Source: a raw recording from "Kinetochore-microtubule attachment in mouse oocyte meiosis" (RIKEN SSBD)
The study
The authors ask how the stability of attachments between kinetochores and spindle microtubules is regulated in space and time during meiosis I in mouse oocytes, looking at Aurora B/C kinases and the phosphatase PP2A.

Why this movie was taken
It is one of several recordings of oocytes expressing a PP2A regulatory subunit (B55, B56 or PR72) fused to three mEGFPs. Here it is B55, according to the folder name. No drug or other treatment is mentioned. Left panel: confocal fluorescence, a maximum projection of 17 planes 1.5 µm apart; green is the B55 fusion, magenta is H2B-mCherry (chromosomes). Right panel: transmitted light, middle plane only. There are 57 frames about 15 min apart, 0 to 839.2 min; 0.068 µm per pixel, field 30 µm. The stage at the first frame is not recorded. Kinetochores and microtubules have no marker of their own. Images are smoothed, gamma 0.8, with one fixed contrast per channel for this movie, so a weak channel may show mostly background; bleaching is uncorrected. Whole-field jumps are probably the microscope re-centring. The recording was not selected for what it shows and may be uneventful.

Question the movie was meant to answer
Where is the B55 fusion in the oocyte relative to the chromosomes, and does this change over time?

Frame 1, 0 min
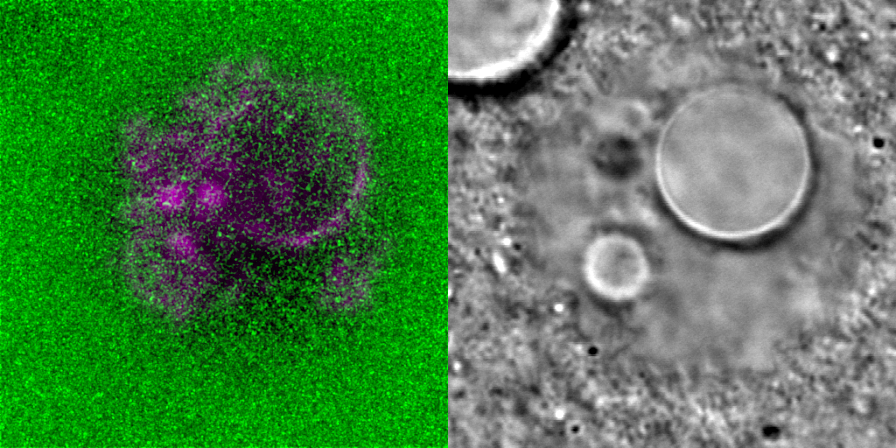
This is a fully grown mouse oocyte still arrested in prophase I, with its nucleus, the germinal vesicle, intact. In transmitted light the nucleus is a smooth area about 20 µm across within granular cytoplasm. It holds a large spherical nucleolus and a smaller round body, probably a second nucleolus. H2B-mCherry marks chromatin curving along part of the large nucleolus, with a few brighter clumps beside it and fainter chromatin elsewhere. Chromatin gathered around the nucleolus is typical of oocytes nearing competence to resume meiosis, but this rim looks incomplete. The sphere outside the nucleus may be an oil droplet left by microinjection.

B55 is a regulatory subunit that directs PP2A to substrates, many of them phosphorylated by CDK1. Here the fusion fills the cytoplasm and is much weaker in the nucleus, with no convincing enrichment on chromatin. Because a maximum projection can add cytoplasm from above and below, the real exclusion is probably stronger.

In other work, CDK1 activation dissolves the envelope, chromosomes condense and a spindle assembles, while Aurora B/C and PP2A act in opposition on kinetochore-microtubule attachments. If this oocyte resumes meiosis, B55 will gain access to the chromosomes, and the recording can test whether it concentrates there or stays diffuse.

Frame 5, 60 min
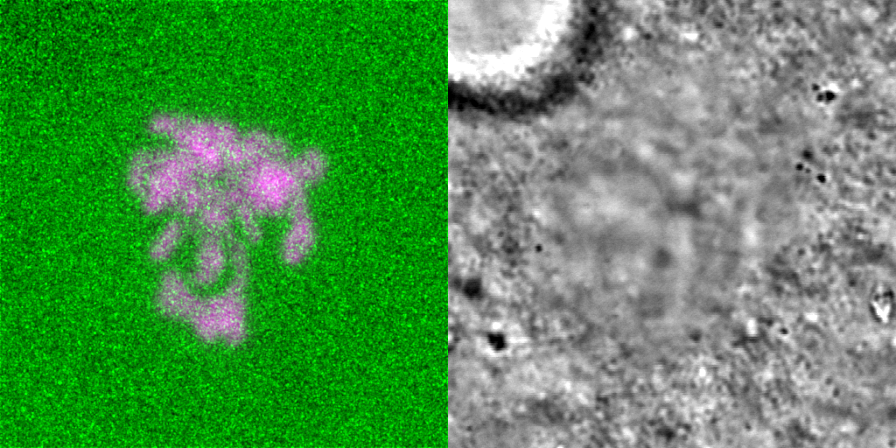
The oocyte has resumed meiosis: its germinal vesicle broke down between 45 and 60 min. Until 45 min the nucleus still excluded B55 and held both nucleoli, although chromatin was already gathering into stronger clumps. By 60 min the nuclear outline and nucleoli have gone, leaving a smoother, granule-poor area that organelles have not yet filled. CDK1 activation probably drove this, by phosphorylating lamins, nuclear pores and nucleolar proteins.

The chromatin has condensed into thick, partly separate bodies, probably bivalents, within a group about 13-15 µm across. H2B-mCherry is much brighter there, as expected when the same histones pack into less volume, though binding of more tagged histone could add to it.

With the barrier lost, B55 has spread into the former nucleus and now roughly matches the cytoplasm. It overlaps the chromosomes in projection but shows no clear enrichment on them, so it has gained access without evident recruitment. Any spindle assembly is invisible here.

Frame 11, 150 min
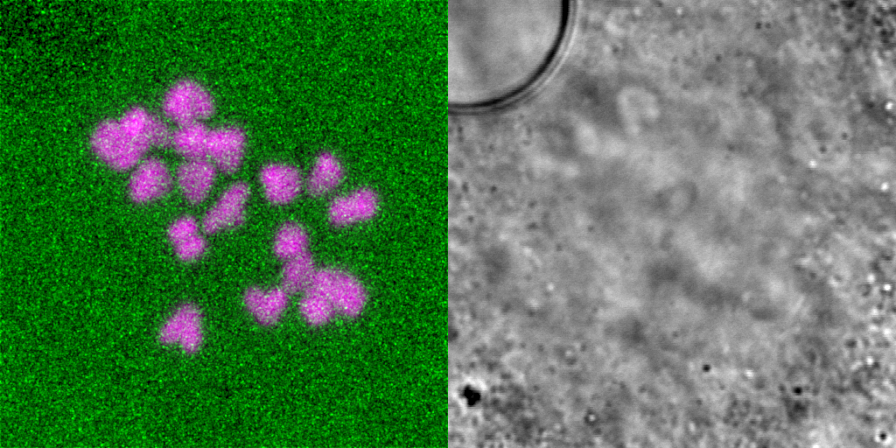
The oocyte is in early prometaphase I, and its chromosomes have separated into individual bivalents without yet lining up. At 75 min they were still in one dense mass plus a smaller group. Between 90 and 120 min these loosened, and the bivalents now spread over about 18-19 µm as short, compact bodies, close to the 20 expected though some overlap. From 120 to 150 min they mainly shifted positions, with no plate.

In other mouse oocytes, a ball of microtubules grows among the chromosomes at this stage and pushes them outward, largely before stable end-on attachments form. That probably drives this dispersal. The granule-poor area has widened, which would fit a growing microtubule mass excluding organelles, but a focus change could contribute.

B55 stays diffuse, with no spots or halos on the bivalents. Its signal has fallen throughout the cytoplasm; bleaching could explain this, so it need not mean protein loss. B55 is weaker at the sphere, supporting an oil droplet.

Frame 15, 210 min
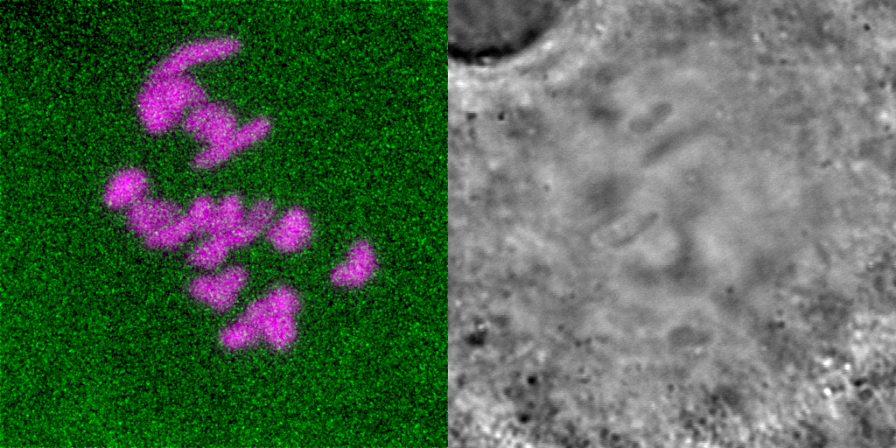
The oocyte is still in prometaphase I, but its bivalents are beginning to come under directed pulling. At 150-165 min most were short, compact bodies. By 180 min some had lengthened, and at 195-210 min several are thin rods, one about 6 µm long and an outer curved one about 7-8 µm, although overlap could exaggerate these lengths. In transmitted light, slender rods lie roughly parallel in the granule-poor area. Microtubules probably pull homologous kinetochores apart while chiasmata hold the homologues together.

Most bivalents now form an uneven band about 21 µm long, with a gap between the upper group and the rest and one bivalent set apart. The rods lie roughly across this band, which hints at an emerging spindle axis, though poles cannot be seen. In other mouse oocytes, chromosomes form a belt as the spindle becomes bipolar. There is no metaphase plate yet.

B55 remains diffuse and continues to dim, with no enrichment even on stretched bivalents; weak kinetochore binding could be hidden by cytoplasmic signal.

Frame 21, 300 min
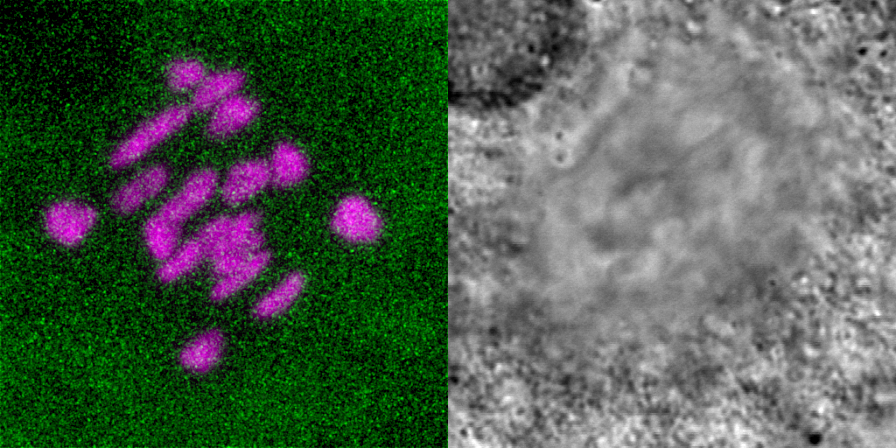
The oocyte is now in later prometaphase I, and most bivalents are under tension along one shared axis. This was not a steady advance: the belt was narrow at 225 min, but by 240-255 min it had loosened into a scattered, partly ring-like group with many compact bodies. From 270 min, and most clearly at 285-300 min, bivalents stretched into nearly parallel rods, several 4-6 µm long. This supports the earlier hint of a spindle axis. Faint parallel streaks and an elongated granule-poor zone fit a bipolar spindle, probably pulling homologous kinetochores toward opposite poles.

Alignment is incomplete. Two compact bivalents lie outside the main group on opposite sides, about 19 µm apart; they probably lack stable bipolar attachment, though end-on views could also look round.

B55 shows no enrichment on stretched or compact bivalents. It now looks weaker around the chromosomes than in the cytoplasm beyond, perhaps because the spindle partly excludes it; the nearby droplet may contribute.

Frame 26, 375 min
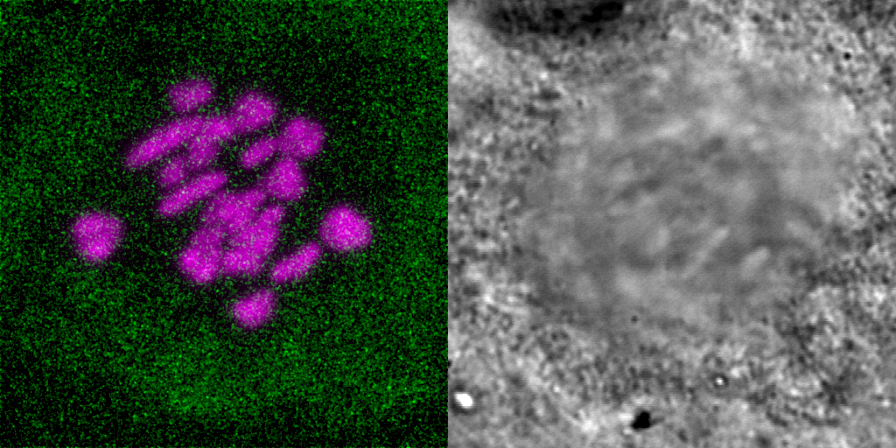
The oocyte remains in late prometaphase I and is still failing to bring every bivalent to the equator, more than 5 h after nuclear breakdown. The belt was most orderly at 330-345 min, with many long, nearly parallel rods. By 375 min it again mixes rods with compact bodies, so tension looks uneven, probably as kinetochore attachments form and are lost. Tilting of the spindle could also shorten bivalents in projection.

The two outlying bivalents have stayed compact on opposite sides, still about 17 µm apart. Their persistence makes a chance end-on view less likely and supports a lack of stable bipolar attachment; they may be held near opposite poles. A third compact bivalent stood apart at 330-345 min, then probably rejoined the belt by 360 min.

B55 remains unenriched on both stretched and outlying bivalents. Its weaker zone roughly matches the granule-poor area, even away from the droplet, strengthening the case for partial spindle exclusion.

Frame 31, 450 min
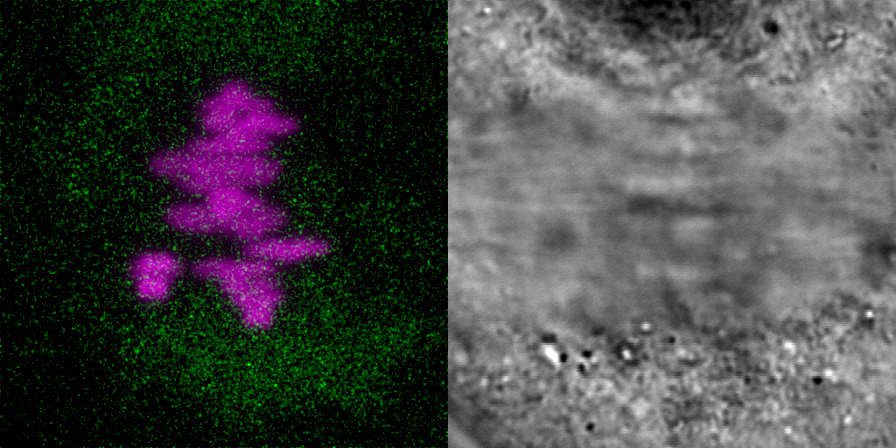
The oocyte is drawing its bivalents into a tighter equatorial belt, but it has not reached full metaphase I alignment. One of the two outlying bivalents was still apart at 405 min and reached the belt's edge by 420 min, probably by gaining attachments to the opposite pole; overlap from spindle rotation could exaggerate this. By 435-450 min the belt is about 17 µm long, crossed by nearly parallel rods, so tension looks more uniform.

The other outlier remains compact, about 6 µm from the belt's midline but close to the tips of its nearest rods. Its two lobes lie across the spindle axis rather than along it, as if both homologues lack opposing pull.

The rods' shared axis has turned by roughly 30-40°. The granule-poor area has lengthened with it, to nearly the field's width, and carries parallel streaks, so the spindle probably rotated and also tipped into the focal plane.

B55 is still unenriched on aligned or outlying bivalents and is brightest in the granular cytoplasm beside the spindle, at about twice the level over the granule-poor area. That fits partial exclusion, but B55 also fades in granular cytoplasm farther out, so sampled depth probably shapes the pattern too.

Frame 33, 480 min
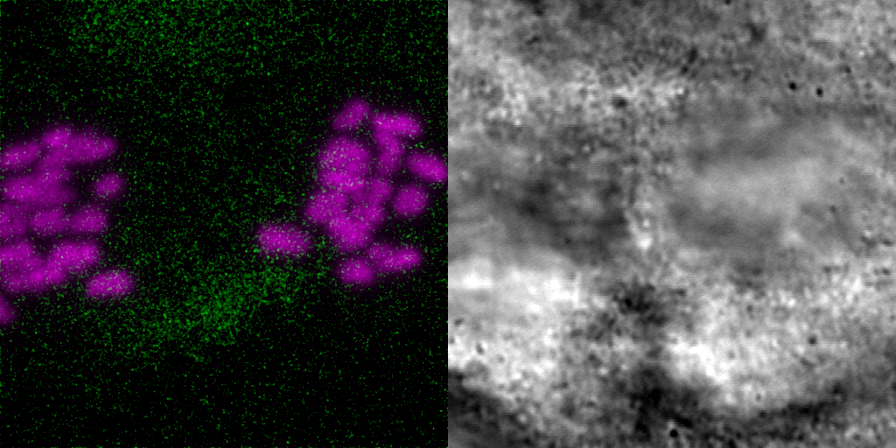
The oocyte has entered anaphase I: between 465 and 480 min it separated its homologous chromosomes into two sets, about 7 h after nuclear breakdown. At 465 min the rods still crossed an intact belt, and the compact outlier had moved close to its edge without clearly stretching. Anaphase therefore began without full alignment being seen. In other mouse oocytes, the spindle checkpoint responds only weakly to a few misaligned bivalents (PMC3898714); APC/C then activates separase, which cleaves arm cohesin.

The sets are now at least 21 µm apart, made of short bodies that are probably paired sister chromatids. The set lying almost wholly in view has one body trailing toward the midzone by about 4 µm, perhaps delayed by faulty attachment; the other set is partly out of view, and the outlier's fate cannot be traced. Granular cytoplasm now crosses the midzone, and the nearby cell edge, though out of focus, looks notched between two lobes opposite it. This is probably an early cleavage furrow, but completed cytokinesis is not shown.

B55 stays in the cytoplasm, including a patch beside the midzone, with no enrichment on separating or trailing chromosomes. Its signal is the weakest so far. PP2A-B55 promotes mitotic exit in other cells, but this shows location, not activity.

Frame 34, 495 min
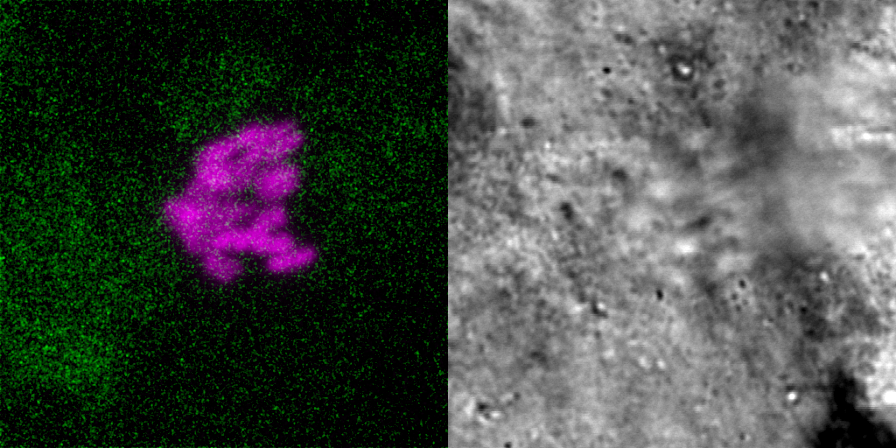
The oocyte is progressing through late anaphase I, and the one chromosome set still in view has drawn together. The separate short bodies of 480 min now largely merge into a cup about 10-11 µm across. Its closed side probably faces a spindle pole, with chromosome arms trailing from the open side, as converging kinetochore fibres would produce. The field has shifted by about 13 µm, judged from cytoplasmic landmarks, so this is most likely the set that was partly out of view, not the one with the trailing body; the partner's absence says nothing about its fate.

A granule-poor, streaked area lies beyond the open side, probably remaining spindle or midzone, while granular cytoplasm fills the opposite side. This is therefore probably the set being retained in the egg. The notch in the cell edge is again visible beside the midzone as a dark wedge, which supports a furrow, though no polar body can be made out.

B55 remains diffuse, strongest in cytoplasm away from the chromosomes and unenriched on them, so anaphase brings no visible recruitment. It is brighter than 15 min earlier, which bleaching cannot produce; a change in sampled depth probably contributed to the earlier dimness.

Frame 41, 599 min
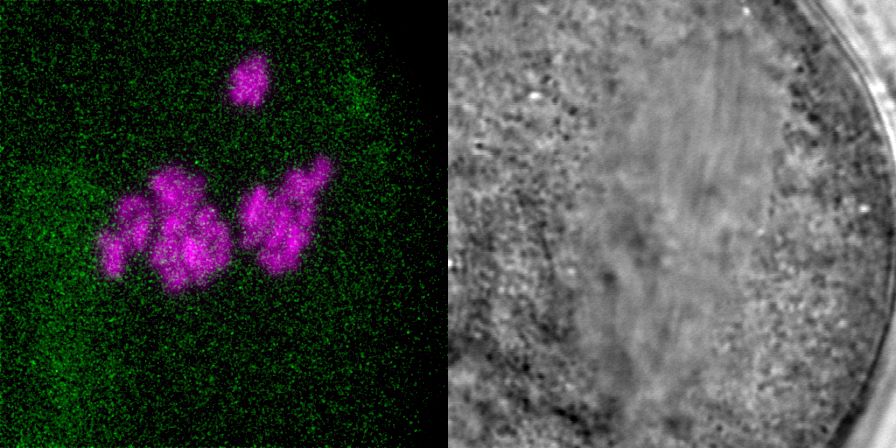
The oocyte has passed from meiosis I into prometaphase II without visibly rebuilding a nucleus. The cup closed into a compact mass about 7.5 by 10 µm by 539 min, and by 569 min it had loosened into separate bodies, probably paired sister chromatids. These spread over about 21 µm by 584 min, then gathered by 599 min into two main groups forming an uneven belt about 16 µm long. One body remains about 9-10 µm away.

The belt crosses a long, granule-poor area whose streaks run roughly parallel to the nearby cortex, so a meiosis II spindle has probably formed there. In other oocytes, CDK1 activity rises again after anaphase I, driving this assembly. The outlier lies along the spindle axis, perhaps without stable bipolar attachment. This supports the set being the egg's own, though polar body extrusion remains unseen.

B55 stays in granular cytoplasm, weak across the spindle area and unenriched on compacted, dispersed or gathered chromosomes.

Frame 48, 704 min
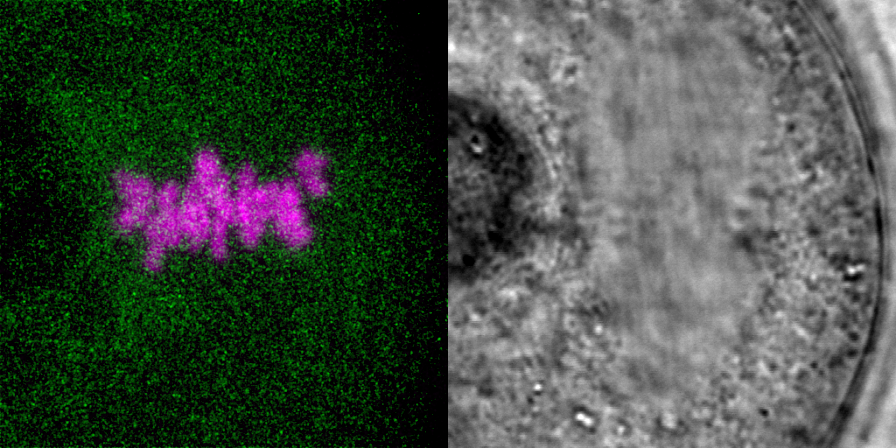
The oocyte has brought its egg chromosomes into metaphase II alignment and is holding them there. By 614 min the outlier was no longer apart, probably captured from both poles and moved to the equator, and the two groups had joined into one belt about 15 µm long. Individual bodies still shift at its edges, such as those displaced at 644 and 689 min, so alignment is dynamic. No sister sets separate over the next 90 min, which fits the metaphase II arrest that Emi2 maintains in vertebrate eggs by inhibiting APC/C (PMC11811201), though that arrest is not yet proven here.

The belt's tilt varies over about 25°, by up to roughly 20° between frames, with the streaks leaning alongside, so the spindle probably rocks while staying roughly parallel to the nearby cortex.

B55 remains unenriched on the aligned chromosomes. Its signal around them has risen since 614 min while the wider cytoplasm changed little, so the deficit over the spindle has almost gone by 690-704 min. A change in sampled depth could explain this. The dark round body beside the spindle, probably the oil droplet, excludes B55 more clearly.

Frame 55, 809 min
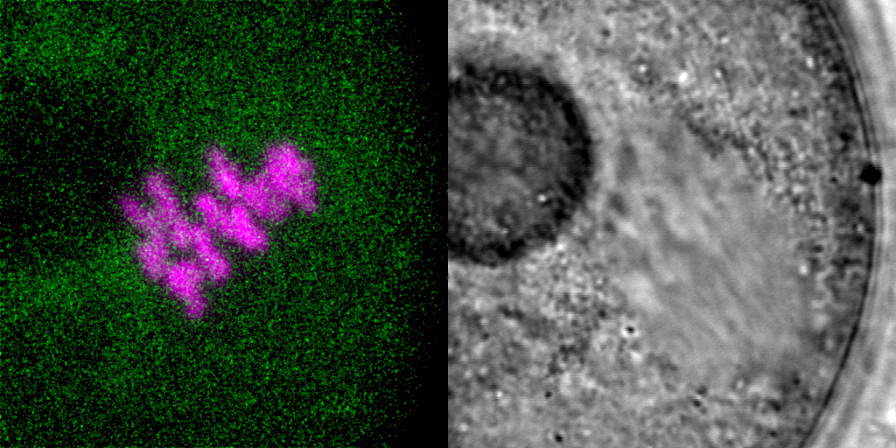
The oocyte is still holding its chromosomes at the metaphase II equator. No sister sets have separated over about 195 min since the belt formed, which strengthens the case for arrest but does not prove it.

The belt remains dynamic. A slender rod crossed it at 719-749 min and stood almost free at about 11 µm long; it was no longer distinct by 779 min. That may be two chromosomes lying end to end, or one briefly stretched by opposing kinetochore fibres.

From 734 min the belt stays tilted, mostly by about 30-35°, and by 809 min the spindle streaks run obliquely, with one end of the granule-poor area close to the cortex. The spindle has therefore turned from its cortex-parallel position to an oblique one, around which it still shifts by about 10°. The oil droplet now sits against its other end and may be pushing it, though actin-driven positioning or a focus change could contribute.

B55 remains diffuse and unenriched on the chromosomes, and is clearly excluded only from the droplet.

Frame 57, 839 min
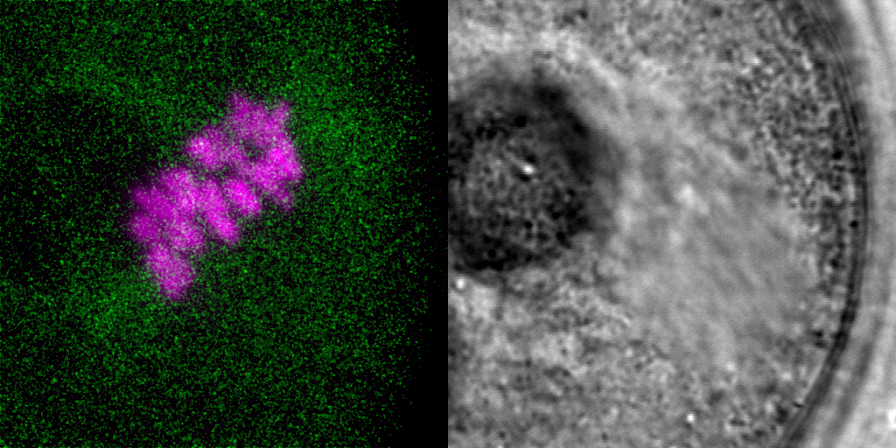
The oocyte ends the recording with its chromosomes still at the metaphase II equator, about 225 min after the belt formed, as expected for an egg held by Emi2 without fertilisation. At 824 min the belt opened into two rows joined at their ends, and by 839 min only a small gap remains toward one end. The rows did not keep moving apart, so this is probably a ring-shaped plate tipping in and out of view rather than anaphase II.

The belt now tilts more steeply, by roughly 15-20°, so the spindle is still turning. Its streaks are fainter, which a focus change could explain.

B55 remains diffuse and unenriched on the chromosomes, much dimmer than at the start but brighter than at anaphase I. Overall, it was excluded from the germinal vesicle, then stayed cytoplasmic, often weaker over the spindle until early meiosis II and not consistently so afterwards. In mitotic cells, BubR1 brings B56 to the outer kinetochore and shugoshin holds it at centromeres (PMC7072534); B55 shows no such recruitment here, though a weak kinetochore pool could be hidden.

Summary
This oocyte resumed meiosis, completed anaphase I and held its chromosomes at the metaphase II equator. At first the germinal vesicle excluded most B55. It broke down between 45 and 60 min, probably through CDK1 activation, as the chromatin condensed. Bivalents dispersed by 150 min, and some stretched into rods from 180 min as microtubules probably pulled homologous kinetochores apart. Alignment was slow and reversible: the belt loosened at 240-255 min, reformed, and mixed stretched with compact bivalents again at 375 min. Two outliers persisted; one joined the belt by 420 min, and the other neared it by 465 min. Homologues separated between 465 and 480 min, about 7 h after nuclear breakdown. A notch in the cell edge beside the midzone at 480-495 min was probably a furrow, but polar body extrusion was not seen. The retained set compacted, then dispersed without visibly rebuilding a nucleus. It formed a belt at 599-614 min that stayed together until 839 min, consistent with metaphase II arrest. B55 remained cytoplasmic. Its signal dimmed until 480 min and then partly recovered, so bleaching alone cannot explain its course; sampled depth or new fusion protein could contribute.

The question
The movie answers this partly. B55 is a diffuse cytoplasmic protein here. Its clearest change is at nuclear breakdown: the germinal vesicle excludes it at 0-45 min, and by 60 min it has reached the chromosomes' surroundings. It then shows no visible enrichment on bivalents in prometaphase I (210 min), stretched or outlying bivalents (450 min), separating homologues (480 min) or meiosis II chromosomes (599 and 839 min). In a B56 recording from the same series, small spots do appear on the bivalents at 390-450 min, so recruitment of that kind can be seen in such images. B55 is weaker over the spindle than in nearby granular cytoplasm at 360-450 min and still at about 600 min, but this difference has almost gone by 690 min. Dim signal, projection and the lack of a kinetochore marker mean a small kinetochore pool cannot be ruled out, and location does not report PP2A activity.

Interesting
1. Anaphase I began although full alignment was never seen, and one body trailed at 480 min, probably in the set leaving the egg. The checkpoint may have tolerated a poorly attached bivalent, or the bivalent may have aligned between frames. Confidence: moderate for incomplete alignment, low for the trailing body being the same bivalent. Test: image kinetochores and Mad2 every 1-2 min, then count the egg's chromosomes. Compare with oocytes without the B55 fusion, since added B55 could itself affect attachment.

2. Bivalents stretched, shortened and stretched again between 225 and 450 min. Attachments may form and be lost repeatedly, but spindle tilt could mimic this. Confidence: moderate for the shape change, low for its cause. Test: track both kinetochores and the spindle poles in 3D, with and without Aurora B/C inhibition.

3. B55 was weaker over the spindle in late meiosis I but not consistently in metaphase II. Microtubules or crowded organelles may limit its distribution, or imaging depth may shape the pattern. A similar dark zone around the chromosomes in the B56 recording suggests it is not specific to B55. Confidence: moderate for the pattern, low for its cause. Test: compare with free 3mEGFP and tubulin in single planes, before and after nocodazole.

